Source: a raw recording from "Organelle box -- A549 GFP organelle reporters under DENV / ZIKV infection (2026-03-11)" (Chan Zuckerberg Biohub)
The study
Live human A549 lung adenocarcinoma cells, each well carrying one GFP-tagged organelle marker, were imaged in 3D every 6 h on a spinning-disk confocal: two uninfected control wells, one with Dengue virus and one with Zika virus.

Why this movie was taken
It is one of 9 LAMP1 fields from the Dengue well (C2), part of a systematic collection; nobody chose it for what it shows, and it may be uneventful. Comparison fields are Zika (well D2) and uninfected (A2, B2). Left panel: GFP-tagged LAMP1, a lysosome marker, as a maximum projection that may not span the cells' whole depth (gamma 0.7, brightest parts can saturate). Right panel: label-free phase of the same field, one plane, reconstructed from brightfield. Scale 0.353 µm per pixel. Only 4 frames, at 0, 6, 12 and 18 h after the first; filming began a few hours after virus was added, exact delay and dose not given. No channel shows which cells are infected. Cells can move, divide or detach unseen between frames. Bleaching, drift and focus are uncorrected. Fields of one well may overlap and are not independent replicates.

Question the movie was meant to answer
Do the LAMP1 signal (amount, brightness, distribution) and the cells' shape, number or attachment change over 18 h in the Dengue well, and does any change differ from the uninfected and Zika wells?

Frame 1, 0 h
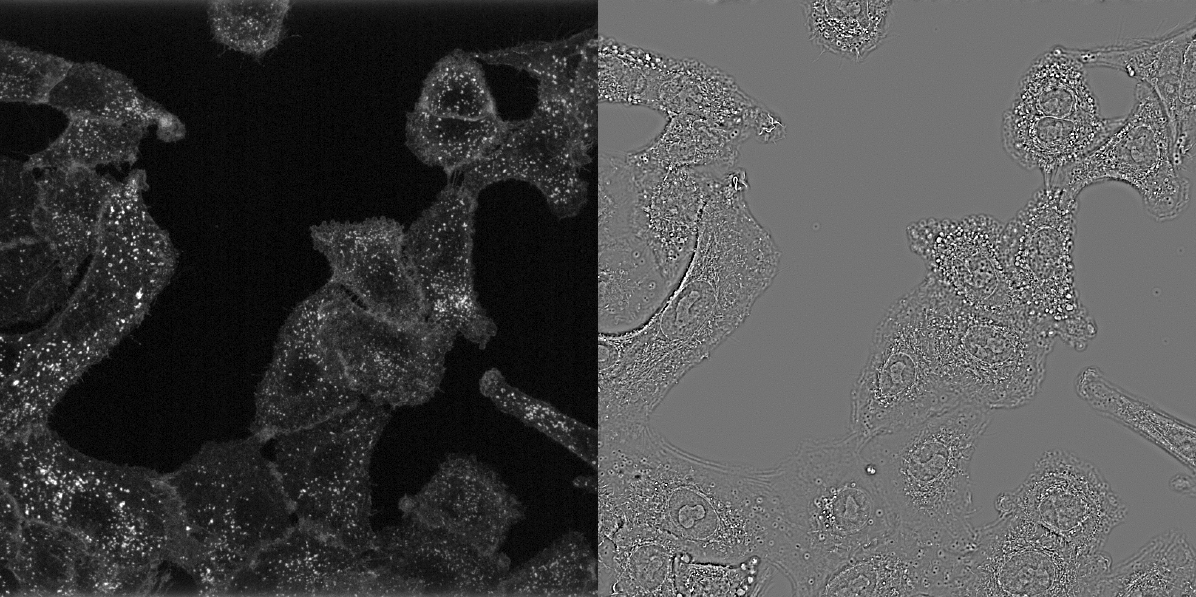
These A549 lung epithelial cells carry GFP on LAMP1, a heavily glycosylated protein of the late endosome and lysosome membrane. Newly made LAMP1 leaves the Golgi for lysosomes, partly by way of the plasma membrane, and motors carry lysosomes along microtubules between the perinuclear region and the periphery. From other work, Dengue enters by endocytosis, fuses mostly in acidified late endosomes [PMC2951369] and replicates on ER-derived membranes, while altering autophagy and lipid turnover [PMC3185800]. The experiment asks whether that burden changes lysosome amount or position, or cell shape and attachment.

At this first time point, a few hours after virus was added, the cells are adherent and mostly look healthy. They form spread islands, partly joined, with open substrate between them, and phase shows intact nuclei with nucleoli and granular cytoplasm. LAMP1 marks many separate puncta dispersed through the cytoplasm and sparing the nuclei, with some local clusters. A fainter haze and outlined margins suggest a surface pool, perhaps increased by tagged-protein expression. The large cell bordering the central gap holds bigger, brighter puncta than the cells across it, so lysosome load or expression already varies. Ruffled free edges suggest active margins. Two cells at the top of the central island and one at the lower edge of the field already carry coarse refractile beads, some along bumpy margins, which could be small blebs or lipid droplets. I see no rounded cells, but neither that nor the beads can tell us which cells are infected.

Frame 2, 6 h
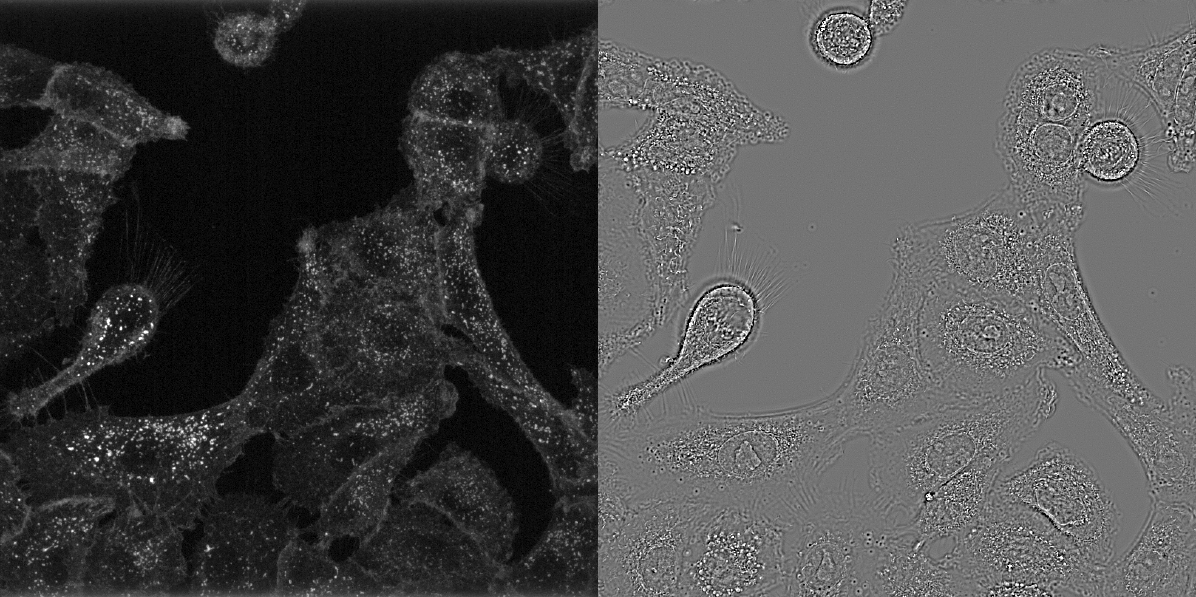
Most cells stay spread and motile, but three have rounded up, a change in adhesion and cortical tension more than in lysosome amount. In the central gap, a pear-shaped cell trails a tail and a fan of retraction fibres, membrane tethers still anchored where its edge used to adhere. Its large, bright LAMP1 puncta and the fibres, most of which lie within the area the large gap-bordering cell covered at 0 h, suggest it is that cell, with its lysosomes now packed into a smaller, thicker body. A rounded cell about 20 µm across beside the upper doublet has similar fibres, and stands where a spread cell was; another of the same size sits at the top edge, touching a second cell. Smooth outlines without blebs fit mitotic rounding or contraction, though early detachment is possible; none shows clear chromosomes, and none can be assigned to Dengue.

Elsewhere, the central island, which already touched the cells below, has flattened and spread up to join the doublet, and the coarse beads on its upper cells have given way to finer granules. One of the cells below the gap concentrates its lysosomes beside the nucleus, mostly toward the gap, a lean it already had at 0 h, perhaps through microtubule transport during polarization. Most others keep dispersed puncta, so no field-wide lysosome shift is evident.

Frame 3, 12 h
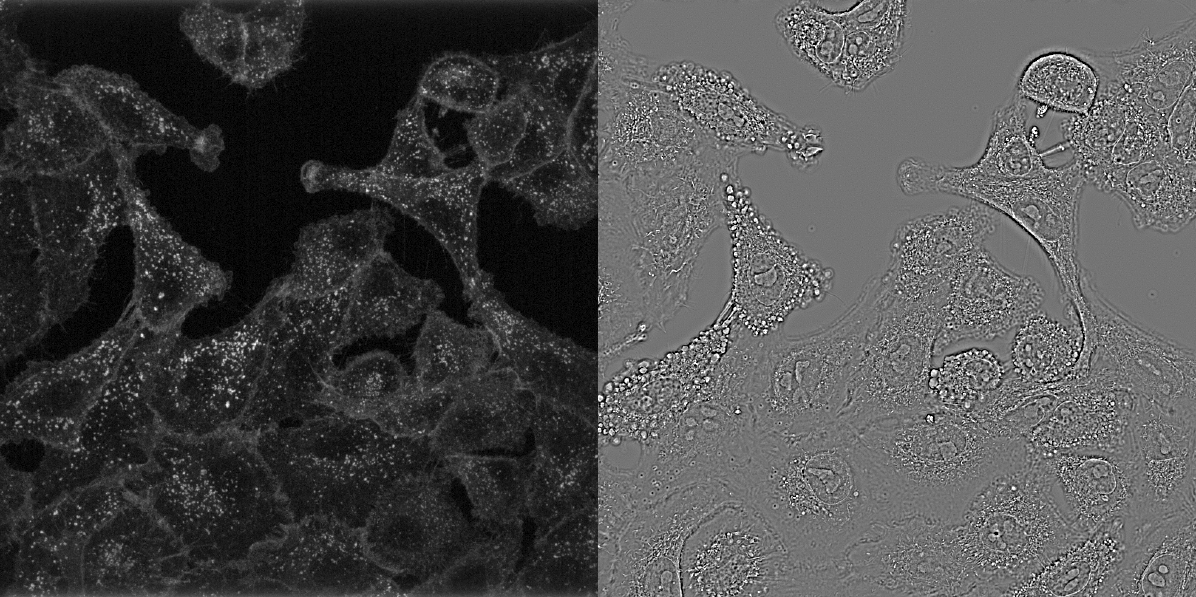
Most cells are still attached and moving, and at least one rounding at 6 h now looks like mitosis. Where the round cell and its neighbour sat at the top edge there are now three nuclei, and two of the flat cells share a LAMP1-lined border, as respread daughters would, although a cell could also have come in from beyond the edge. Spread cells, including a closely packed group, also occupy the place of the round cell beside the doublet, and a new dome-shaped round cell has appeared nearby. The pear-shaped cell is gone; it may have respread or divided into the triangular and elongated cells now there, but the 6 h gap hides this.

Those two cells, one at the upper left and a compact cell in the central island now carry coarse refractile beads in phase, many at the margin. A faint LAMP1 haze outlines some of the outermost bulges, as expected for plasma-membrane blebs, while the beads show no bright enlarged LAMP1 rings, so swollen lysosomes are unlikely; inner beads could be blebs seen from above or lipid droplets. Infection stress is possible, but uninfected fields of this experiment show the same beading.

Cells facing the gap extend ruffled, LAMP1-hazy tips, probably folded plasma membrane. Puncta remain mostly dispersed; the cluster below the gap has spread around its nucleus, if that is the same cell.

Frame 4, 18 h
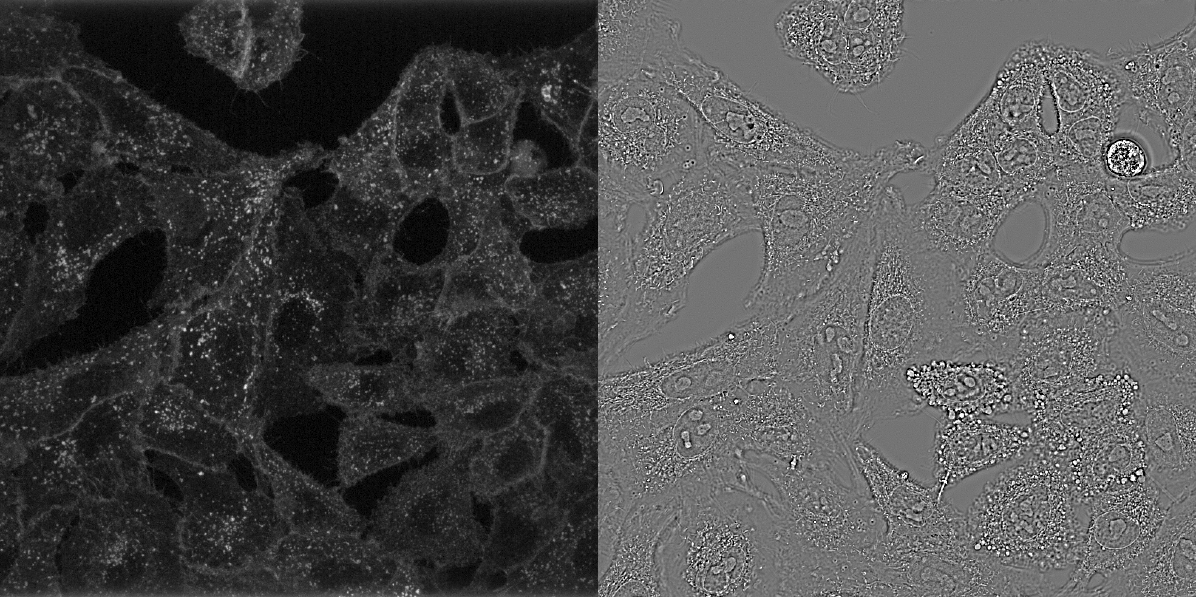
The A549 cells have mostly closed the central gap by spreading and migrating. The opposing ruffled tips seen at 12 h have given way to a bridge, and a nearly continuous sheet, covering about 86% of the field against 78% at 12 h, now encloses smaller holes. A new opening lower in the island, over substrate that was covered at 12 h, suggests that cells moved as well as multiplied. Two flat neighbours with a LAMP1-lined border replace the upper dome-shaped cell, which fits division, though the split itself was missed.

Smooth, spread cells now fill the left side where beaded cells stood, so that beading was probably reversible, unless those cells left or were replaced. Beads persist on a cell at the lower opening, probably the earlier compact one, and on several neighbours. A round, coarsely granular cell with hazy LAMP1 is only about 14 µm across, smaller than the smooth 20 µm round cells at 6 h, so a shrinking, dying or detached cell seems likelier than one entering mitosis.

LAMP1 puncta mostly stay dispersed; one central cell gathers them in an arc beside its nucleus. A cell at the upper right holds a bright, ring-like LAMP1 body about 3 by 5 µm, the largest in the frame, where a ring of about 2 µm was seen at 12 h; fusing or tightly clustered lysosomes would look like this. There is no clear field-wide lysosome shift or cell loss. Puncta have dimmed since 0 h, but they dim similarly in uninfected fields, so bleaching or cell spreading is enough to explain it and nothing points to Dengue.

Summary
LAMP1 sits in the membranes of late endosomes and lysosomes, which motors carry along microtubules; a smaller pool probably reaches the plasma membrane. Over 18 h these A549 cells rearranged far more than their lysosomes did. At 0 h they formed partly joined islands with dispersed LAMP1 puncta; puncta size and brightness already varied between cells, and a few cells were coarsely beaded. By 6 h the island had spread, while three cells had rounded or contracted, two of them clearly trailing retraction fibres. At 12 h two flat cells shared a border where the top round cell had been. A second cell already touched that round cell at 6 h, but three nuclei now lay there, so division is likely, short of a cell entering from beyond the edge. Also at 12 h, ruffled tips faced each other across the gap and several cells carried coarse refractile beads. By 18 h a bridge had joined the two sides, the left-hand cells looked smooth, and beads persisted on a cluster beside the lower opening. Spreading, migration and probably division raised cell cover from about 59% to 86% of the field.

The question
Largely answered, with a limited comparison: no Dengue-specific change is evident. Puncta stay mostly dispersed in all four frames. A clustering index of the brightest puncta changes little, 1.75 to 2.0 here, against 2.0 to 2.7 in three uninfected fields. Local perinuclear gathering, below the gap at 6 h and in one central cell at 18 h, is not field-wide. Mean peak brightness of puncta falls by about 26%, but it also falls by 17 to 24% in the uninfected fields, 27% in one Zika field and 20% in a second Dengue field, while the diffuse LAMP1 haze is nearly steady. Bleaching and cell spreading could explain this. Cell cover rises in every field compared (uninfected 43–49% to 60–69%), and cell number here probably does too. Beading occurs in all three uninfected fields, and one also shows a blebbing cell on retraction fibres, so neither marks infection. There is no mass detachment. A small effect cannot be excluded: infected cells are unmarked, there is one well per virus, few fields were compared, and some or all of these cells may be uninfected or early in infection.

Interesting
1. Refractile beading seems to come and go. Two island cells were beaded at 0 h, the island was smoother at 6 h, and beading was strongest at 12 h. Neighbours often share it. A faint LAMP1 haze outlines some of the outermost bulges, as it does more plainly on a blebbing uninfected cell, so part of it is probably membrane blebbing; inner beads could be lipid droplets. I am confident of the beads, and that they are not specific to Dengue, but less so of their nature or reversibility. Imaging every few minutes with membrane and lipid-droplet dyes, then staining for viral antigen, would test this.

2. LAMP1 outlines many cell borders, notably between the top pair at 12 and 18 h, and does so in uninfected cells too. This could be surface LAMP1, through which much new LAMP1 passes on its way to lysosomes [PMC13193097], raised by overexpression, or simply two membranes overlapping in projection. Confidence is moderate. Surface antibody staining without permeabilization, plus single z-planes, would separate these.

3. Neighbouring cells differ in lysosome load, most clearly the large cell at 0 h and the probably identical pear-shaped cell at 6 h. At 18 h one upper-right cell holds a ring-like LAMP1 body about 3 by 5 µm, after a ring of about 2 µm at 12 h. Uninfected fields hold even brighter cells and larger bright clusters, so expression level, lysosome fusion or cell age are better candidates than infection. The difference is clear, its cause unknown. LysoTracker, endogenous LAMP1 staining and lineage tracking would test it.

